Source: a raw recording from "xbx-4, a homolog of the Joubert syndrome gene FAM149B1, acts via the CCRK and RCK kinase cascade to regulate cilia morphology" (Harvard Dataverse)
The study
The authors filmed GFP-tagged XBX-4 in sensory cilia of live C. elegans, in wild type and in mutants of dyf-18 (the worm CCRK kinase), in amphid, phasmid and AWA neurons, to make kymographs and measure particle velocities. All deposited recordings are included, both those used for kymographs and those filed as not moving or discarded, so movement should not be assumed.

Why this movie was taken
It is one of several wild-type recordings of the tail, at the phasmid cilia. Grey is XBX-4::GFP, expressed from the xbx-4 promoter (promoter and tag order inferred from the file name). Dendrites and tissue autofluorescence may also be in the field. One channel (488 nm), single plane, 512 x 512 px, 0.133 µm per pixel; 368 frames, 0.301 s apart, 0 to 110.4 s. No stimulus is recorded; age, immobilisation and body orientation are unknown. Light smoothing, fixed contrast with gamma 0.57 (brightest spots may clip), no bleach correction. The stack was probably motion-aligned by the authors, so shifting black edges and whole-image jumps or rotations can be artefacts.

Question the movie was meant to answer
How is XBX-4::GFP distributed in wild-type phasmid cilia, and does any of it move along them, in which direction and how fast?

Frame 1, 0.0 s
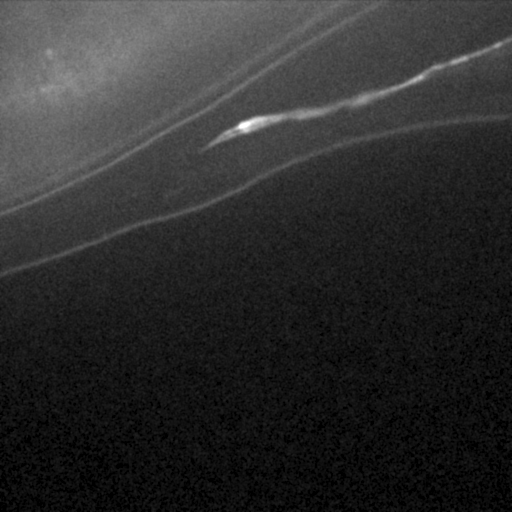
The phasmids are paired sensory organs in the worm's tail. On each side, the PHA and PHB neurons send dendrites to a small opening formed by glia, each ending in a microtubule-based cilium. In other work, intraflagellar transport (IFT) supplies these cilia: kinesin-II and OSM-3 carry cargo tipward at roughly 0.7 to 1.2 µm/s, and IFT dynein returns it at about 1.7 µm/s (PMC5331336). The CCRK kinase DYF-18 helps control ciliary length and IFT. This movie asks whether XBX-4, the FAM149B1 homolog, rides along the cilium or stays put; at 0.3 s per frame, IFT-like speeds should be resolvable.

At the start, XBX-4::GFP fills a long process, most likely bundled dendrites, and concentrates in a swelling near its end, probably the ciliary base region. Beyond it, a taper about 7 µm long, close to known C. elegans cilium length (about 7 µm, PMC9300729), splits into fine strands that fit paired PHA and PHB cilia. XBX-4 therefore seems to enter the cilium while accumulating most at its base, although overlapping cells and clipping could exaggerate that peak. The uneven dendritic signal could be local pools, varicosities or focus. The fainter lines flanking the process are probably cuticle, and the diffuse glow is tissue autofluorescence. One frame cannot show movement.

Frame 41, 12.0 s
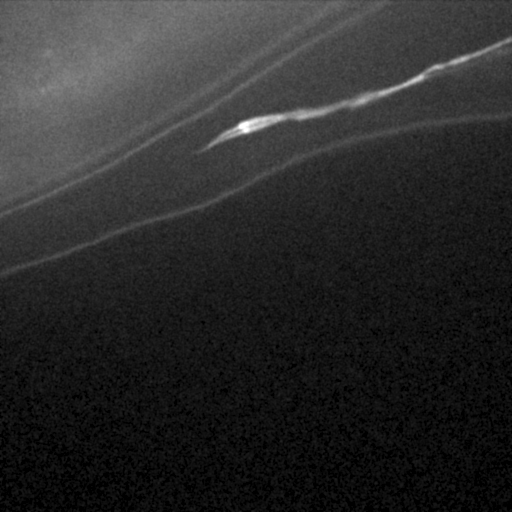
XBX-4 holds a stable overall distribution over these 12 s: the pool at the presumed ciliary base stays the brightest point and does not move, and the cilia beyond it remain labelled. Within that steady signal, small brightness fluctuations already tend to travel from the base toward the tip at roughly 0.5 to 0.8 µm/s, a speed fitting kinesin-driven IFT. Over so few seconds, and with focus about to change, this is only tentative; no single particle stands out. Most of the XBX-4 here is persistently present, either retained or in balanced exchange.

The one clear change comes after 9.9 s, when the dendrites and cilia sharpen together and the base resolves into adjacent bright spots with separate strands. The dendrites brighten by more than half while the cilia gain less than a fifth, and the body spots and cuticle lines soften at the same time, so the worm probably tilted or shifted in depth; this is not XBX-4 influx or ciliary growth. The dendrites also look more continuous now, favouring focus as part of their earlier patchiness.

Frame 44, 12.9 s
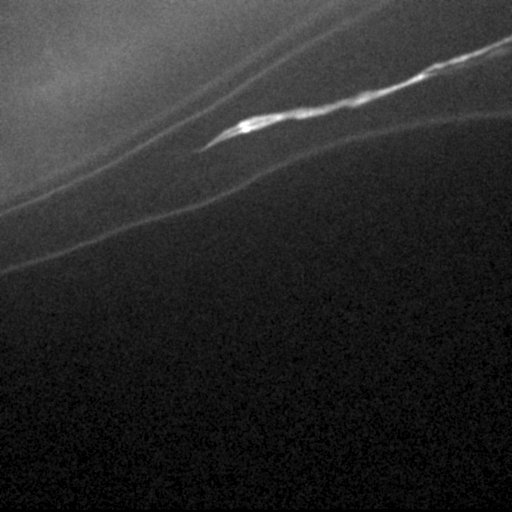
The XBX-4 pattern along the neurons does not rearrange over this 0.9 s. What emerges is clearer anatomy: proximal to the cilia, a second, fainter XBX-4-labelled process now separates from the main dendrite and joins it at the small bend. It was already faintly present and sharpens gradually while the autofluorescent body spots blur further, so the worm is probably still drifting in depth; the process has not grown or suddenly filled with protein. This strengthens the earlier reading of a bundle, most likely the PHA and PHB dendrites running together to the shared opening, although the frames cannot assign either identity.

The brightest XBX-4 pool stays at the presumed ciliary base. The last micrometre or two of the cilium roughly doubles in brightness while its detectable end, about 8 µm out, advances only slightly; a dim distal segment coming into focus explains this better than protein arriving, because the dendrites are brightening at the same moment. An IFT particle would cover only about 0.6 to 1.1 µm in this time, so the brief interval says little about transport.

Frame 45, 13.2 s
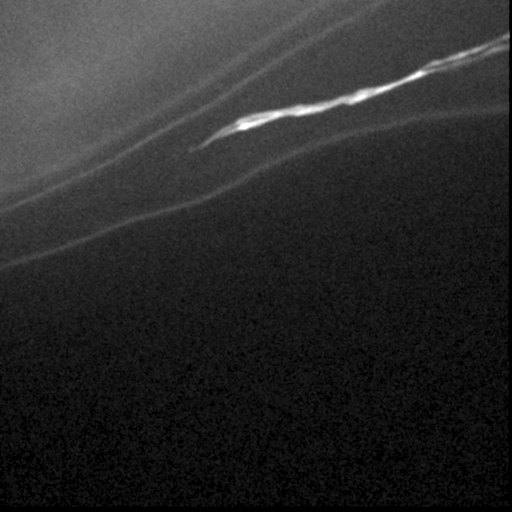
The tail tissue most likely shifts or rolls in depth during this single 0.3 s step, exposing more of the same XBX-4-labelled neurons. The second dendrite becomes much more distinct proximal to the bend, XBX-4 along the shared bundle brightens by about half, and the cuticle outline moves relative to the cilia.

The ciliary tip lights up: XBX-4 in the last micrometre, faint at 12.9 s, nearly triples in brightness, while the detectable end moves out only about 0.3 µm, to a little over 8 µm. Growth cannot do this in 0.3 s, and the tip was already dimly labelled, so an existing distal segment has come into focus. In other work the last 1 to 2 µm of phasmid cilia is commonly bent out of the focal plane (PMC5331336), which fits. The opening estimate of about 7 µm was therefore an underestimate, assuming the bright swelling marks the base.

At that base, one of the two neighbouring spots, until now the brighter, dims by about a sixth while the other holds steady. A tilt placing the paired endings at different depths explains this better than XBX-4 passing between them. No particle transport can be identified from this step.

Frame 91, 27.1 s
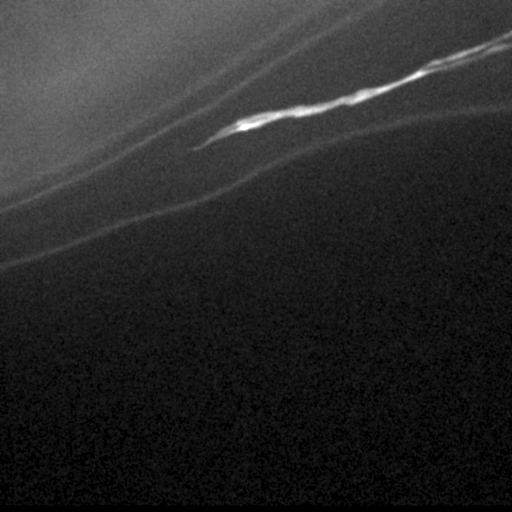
XBX-4 is probably moving tipward inside the cilia while its bulk distribution holds steady. Small brightness fluctuations appear progressively later with distance from the base, travelling toward the tip at about 0.6 to 0.7 µm/s, within the range of kinesin-driven IFT; the dendrites show no such directed shift, so tissue drift is an unlikely cause. Each passing fluctuation is only a few percent of the local signal, which is why no lone train stands out by eye. No equivalent flow back to the base is clear.

Against this faint flow, the presumed ciliary base remains the brightest pool, the cilia taper from it, and the dendrites keep their separation proximal to the bend. The tip that lit up at 13.2 s stays visible at the same reach, a little over 8 µm from the base, which supports the reading that an existing segment came into focus.

The bright swellings along the dendrites also stay in place. They are therefore unlikely to be packets in steady motor transport, which at about 1 µm/s would have moved some 14 µm. Varicosities, crossings of neighbouring dendrites or anchored XBX-4 remain possible. Most XBX-4 thus looks retained or in balanced exchange, with a small mobile fraction on top.

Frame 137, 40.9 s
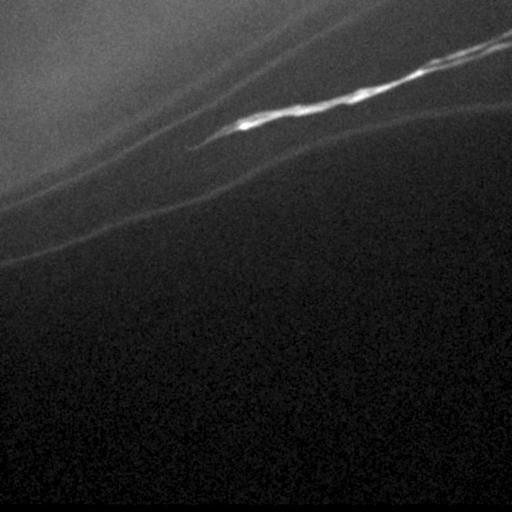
XBX-4 continues to flow faintly tipward through the proximal cilia, at about 0.7 µm/s, while its layout stays the same for another 14 s: peak at the presumed ciliary base, weaker signal along the tapering cilia and swellings fixed along the dendrites. The speed suits IFT driven by kinesin-II with OSM-3, although nothing here labels a motor.

The clearest change is unequal fading. The cilia lose about a fifth to a quarter of their XBX-4 signal, and one of the two basal spots dims by about a sixth while its neighbour barely changes, so the base now reads as one compact bright spot. Proximal to the bend the original dendrite also dims, and the second becomes more nearly equal to it. The shared bundle keeps its brightness, so bleaching or a neuron-wide loss of XBX-4 cannot alone explain the pattern. Because the cuticle outline moves slightly as well, a small continuing roll that takes one cell's ending out of focus is the likeliest cause; protein gathering at the base is not supported, since neither spot gains signal. The ciliary tip stays about 8.5 µm from the base along its curve, so the cilia neither grow nor shrink measurably.

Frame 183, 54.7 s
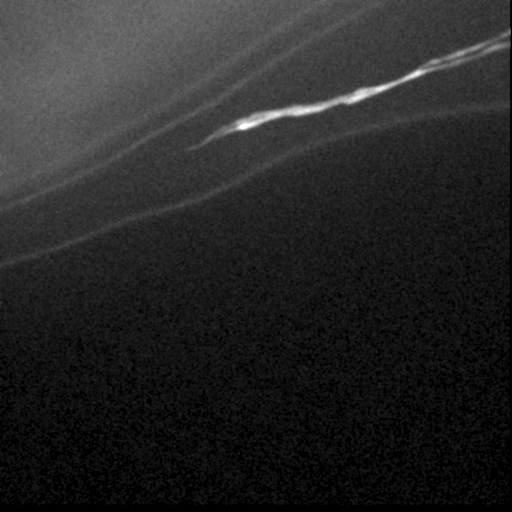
The XBX-4 distribution hardly changes over these 14 s. The pool at the presumed ciliary base, the swellings along the dendrites and the paired dendrites proximal to the bend all keep their places, and the base, cilia and dendrites hold their brightness to within several percent.

This stillness helps judge the previous interval. The cilia stop fading and the basal spots keep their proportions, so neither a steady export of XBX-4 from the cilia nor a build-up at the base was under way; a small roll that has now largely settled explains the earlier shift better. The ciliary tip stays about 8.5 µm from the base. XBX-4 there forms a small spot at least as bright as the stretch just before it, so the signal does not simply thin out to nothing. Cargo collecting where IFT trains turn around is one possibility, and the bent tip lying in better focus is another.

The tipward flow is still detectable but weaker, and no return flow is. Most visible XBX-4 keeps a fixed pattern, whether tethered or in balanced exchange, with only a small moving fraction.

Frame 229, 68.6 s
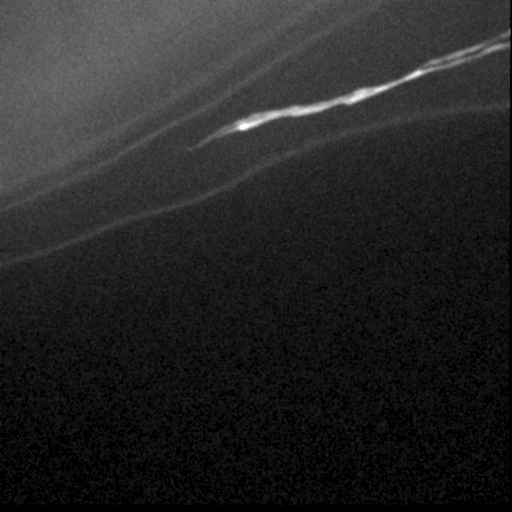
XBX-4 keeps the same layout for another 14 s. It remains most concentrated at the presumed ciliary base, the dendritic swellings stay put, and the paired dendrites hold their separation, so this pattern has persisted for nearly a minute since the shift at 13.2 s. At about 1 µm/s, swellings carried steadily by motors would have left these positions, which again favours fixed varicosities, crossings or anchored protein.

The balance between the two neurons is changing, however. The original dendrite dims by about 15% proximal to the bend while the second brightens by about a fifth, so that the two are now equal, and the cilia lose another tenth or more. Opposite changes in neighbouring dendrites cannot come from bleaching alone; a renewed slow roll between them is likelier than XBX-4 changing in both cells.

The ciliary tip still lies about 8.5 µm from the base and ends in the same small XBX-4 spot, with no signal beyond it above the background. In this interval fluctuations toward the tip and toward the base are about equally weak, so these seconds on their own show no direction of transport.

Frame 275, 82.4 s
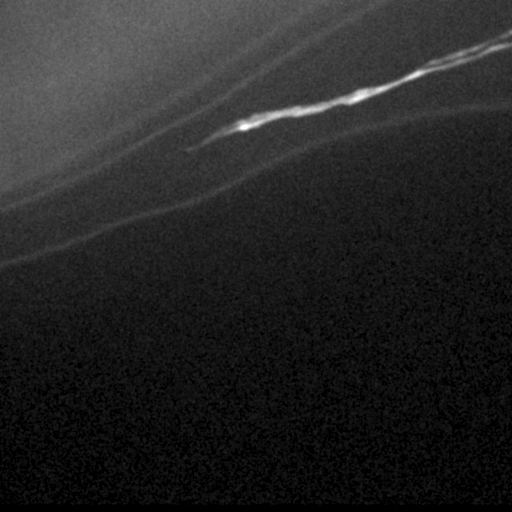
XBX-4 keeps its established layout for another 14 s. The presumed ciliary base stays brightest, the dendritic swellings hold their places, and the cilia still taper to a tip about 8.5 µm away. The base loses only about 6% of its signal and the cilia about a tenth, so neither rapid net export nor strong bleaching is evident.

The second dendrite, the fainter one since it first separated, has now overtaken the original one, which dims further. The cuticle outline shifts slightly relative to the neurons, consistent with a slow roll that brings one phasmid neuron into focus as the other leaves it.

Within the first few micrometres of the cilia the tipward flow of XBX-4 is clear again, at about 0.7 µm/s, with no matching return flow. At the far end the small terminal spot is now about one and a half times as bright as the stretch just before it. That would fit tipward-carried XBX-4 pausing at the tip, but fading of the neighbouring stretch out of focus could produce the same contrast. The persistent pattern still means mostly retained or evenly exchanged XBX-4, with a small mobile fraction.

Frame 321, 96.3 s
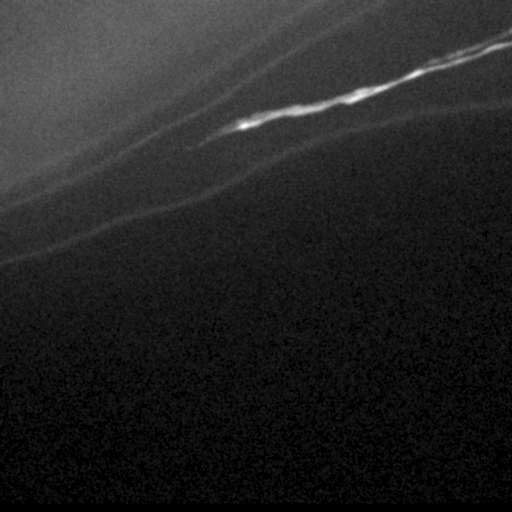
XBX-4 keeps the same overall layout for another 14 s: the presumed ciliary base remains its brightest pool, the dendritic swellings hold their places, and the labelled ciliary tip stays about 8.5 µm away. The cilia therefore neither extend nor retract measurably.

Their XBX-4 signal falls faster than before, by about a quarter along the cilia and nearly a fifth at the base. The original dendrite, now the fainter, drops by about a fifth as well, while its neighbour brightens by about as much. Bleaching or XBX-4 loss throughout the neurons should have weakened all of them, so the tissue probably rolls further, taking the cilia and one dendrite out of focus, and the cuticle also shifts slightly. The tissue had thus not fully settled, as the 54.7 s note suggested. Some bleaching probably adds to this, and local XBX-4 loss from the cilia cannot be excluded.

Fluctuations still travel tipward along the cilia at an IFT-like speed of roughly 0.6 to 0.9 µm/s, with none detectable in the return direction.

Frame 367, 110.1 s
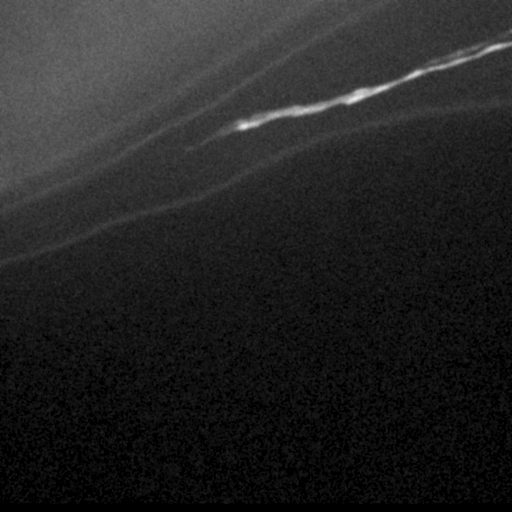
XBX-4 keeps its layout to the end of the recording, with its peak at the presumed ciliary base, fixed swellings along the dendrites and a weaker signal tapering to a small terminal spot still about 8.5 µm from the base. The cilia neither lengthen nor shorten measurably.

The signal keeps declining: the base and cilia each lose roughly another 15%, and the original dendrite a fifth, while the second dendrite brightens again. The roll seen in the previous interval therefore continues, with bleaching probably adding to it; slow XBX-4 loss from the cilia is not excluded but is not needed.

Over the whole movie, most visible XBX-4 holds a base-enriched pattern, probably through anchoring or balanced exchange, and a small fraction moves through it. Between about 1 and 4 µm from the base, fluctuations travel tipward at about 0.7 µm/s; farther out the estimate is about 0.85 µm/s, with an uncertainty of 0.6 to 1.2. In other work trains speed up along the cilium as OSM-3 replaces kinesin-II (PMC11043347), which this hints at but cannot prove. No return flow was found, although dynein-borne cargo below a few percent of the signal would be missed.

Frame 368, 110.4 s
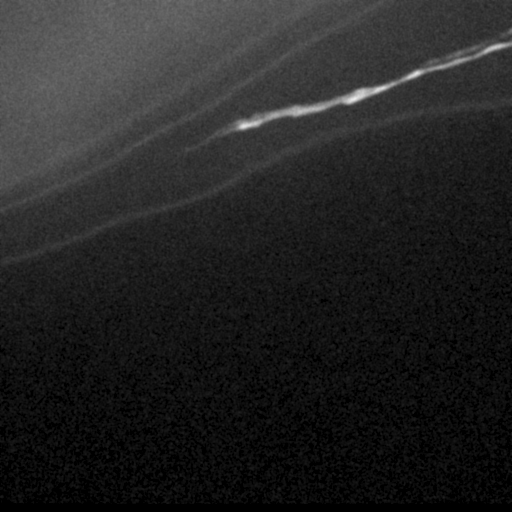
XBX-4 keeps its distribution through this last 0.3 s: the pool at the presumed ciliary base, the dendritic swellings and the tip about 8.5 µm from the base all hold their places. The basal spot and the swelling at the bend do not soften further, and the swelling may even look slightly crisper. This fits a small focus fluctuation better than continuing XBX-4 loss, particularly as the cuticle outline also shifts slightly relative to the neurons.

An IFT particle would advance only about 0.2 to 0.4 µm in this step, close to the optical resolution, so the step itself adds nothing on transport. The conclusion stands that most visible XBX-4 occupies a persistent, base-enriched pattern, with a small fraction moving tipward through the cilia at about 0.7 µm/s. Without a separate marker for the ciliary base, the boundary between dendrite and cilium remains an inference from shape and length.

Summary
The phasmid neurons PHA and PHB send dendrites to a shared opening in the tail, where each ends in a cilium. In other work, kinesins carry cargo tipward along such cilia and dynein returns it. Here XBX-4::GFP fills two bundled dendrites, peaks at a swelling that is probably the ciliary base, and continues more weakly into tapering cilia. A small part of it moves tipward.

At 0.0 s one dendrite and about 7 µm of cilium were traceable. Between about 10 and 13.2 s, dendrites and cilia sharpened, the second dendrite emerged, and the tip, already faint, lit up a little over 8 µm from the base. That fits a tissue shift in depth, not growth.

From 13.2 to 110.4 s the basal pool, dendritic swellings and tip, about 8.5 µm out, kept their places. The cilia lost nearly two thirds of their signal and the base almost half. The original dendrite dimmed while the second, at first fainter, matched it by about 69 s and then became the brighter. Slow rolling plus bleaching probably explains this, with protein loss possible. Anchoring or balanced exchange could both maintain the pattern.

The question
The movie answers most of this. Distribution: XBX-4 occupies dendrites and cilia, is brightest at the presumed base, falls along the cilium and ends in a small terminal spot (54.7 and 82.4 s). Overlap, early clipping and the lack of a base marker limit how precisely the enrichment can be stated.

Movement: yes, toward the tip. Single particles do not stand out, but at the full frame rate brightness fluctuations in the cilium arrive later the farther they are from the base, at about 0.7 µm/s between 1 and 4 µm out (95% range 0.65 to 0.75) and about 0.85 µm/s (0.6 to 1.2) beyond. The dendrites show no such directed shift. The signal is a few percent of local brightness, clearest at 13 to 41 s and 69 to 82 s, and indistinct at 55 to 69 s. The speed fits kinesin-driven IFT, but no motor is labelled. No return movement was detected; at dynein's 1.7 µm/s (PMC5331336), trains below about 3% of the signal would have been missed. Of three sister wild-type recordings, one shows the tipward flow clearly, at about 1 µm/s; the other two are ambiguous or show none.

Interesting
1. Most XBX-4 stays while a little travels. XBX-4 could bind IFT trains briefly, or a large diffusing or anchored pool could hide them. I am confident of the tipward direction, moderately of the speed, and not of the mobile share. Photobleaching the cilium and co-imaging an IFT marker would separate these.

2. XBX-4 swellings lie roughly 8 and 16 µm proximal to the presumed base and stay put from 13.2 to 110.4 s. They could be varicosities, dendrite crossings or anchored protein. I am confident they are stationary, but not of their cause. A membrane or cytosolic marker and photobleaching would separate volume from retention.

3. A small XBX-4 spot persists at the ciliary tip, by 82.4 s about one and a half times as bright as the stretch just before it. Cargo pausing where trains turn around would fit tipward delivery, but a bent tip in better focus would look the same. Confidence is moderate for the spot and low for its meaning. Rapid z-stacks with a ciliary filler and a tubulin marker would test it.

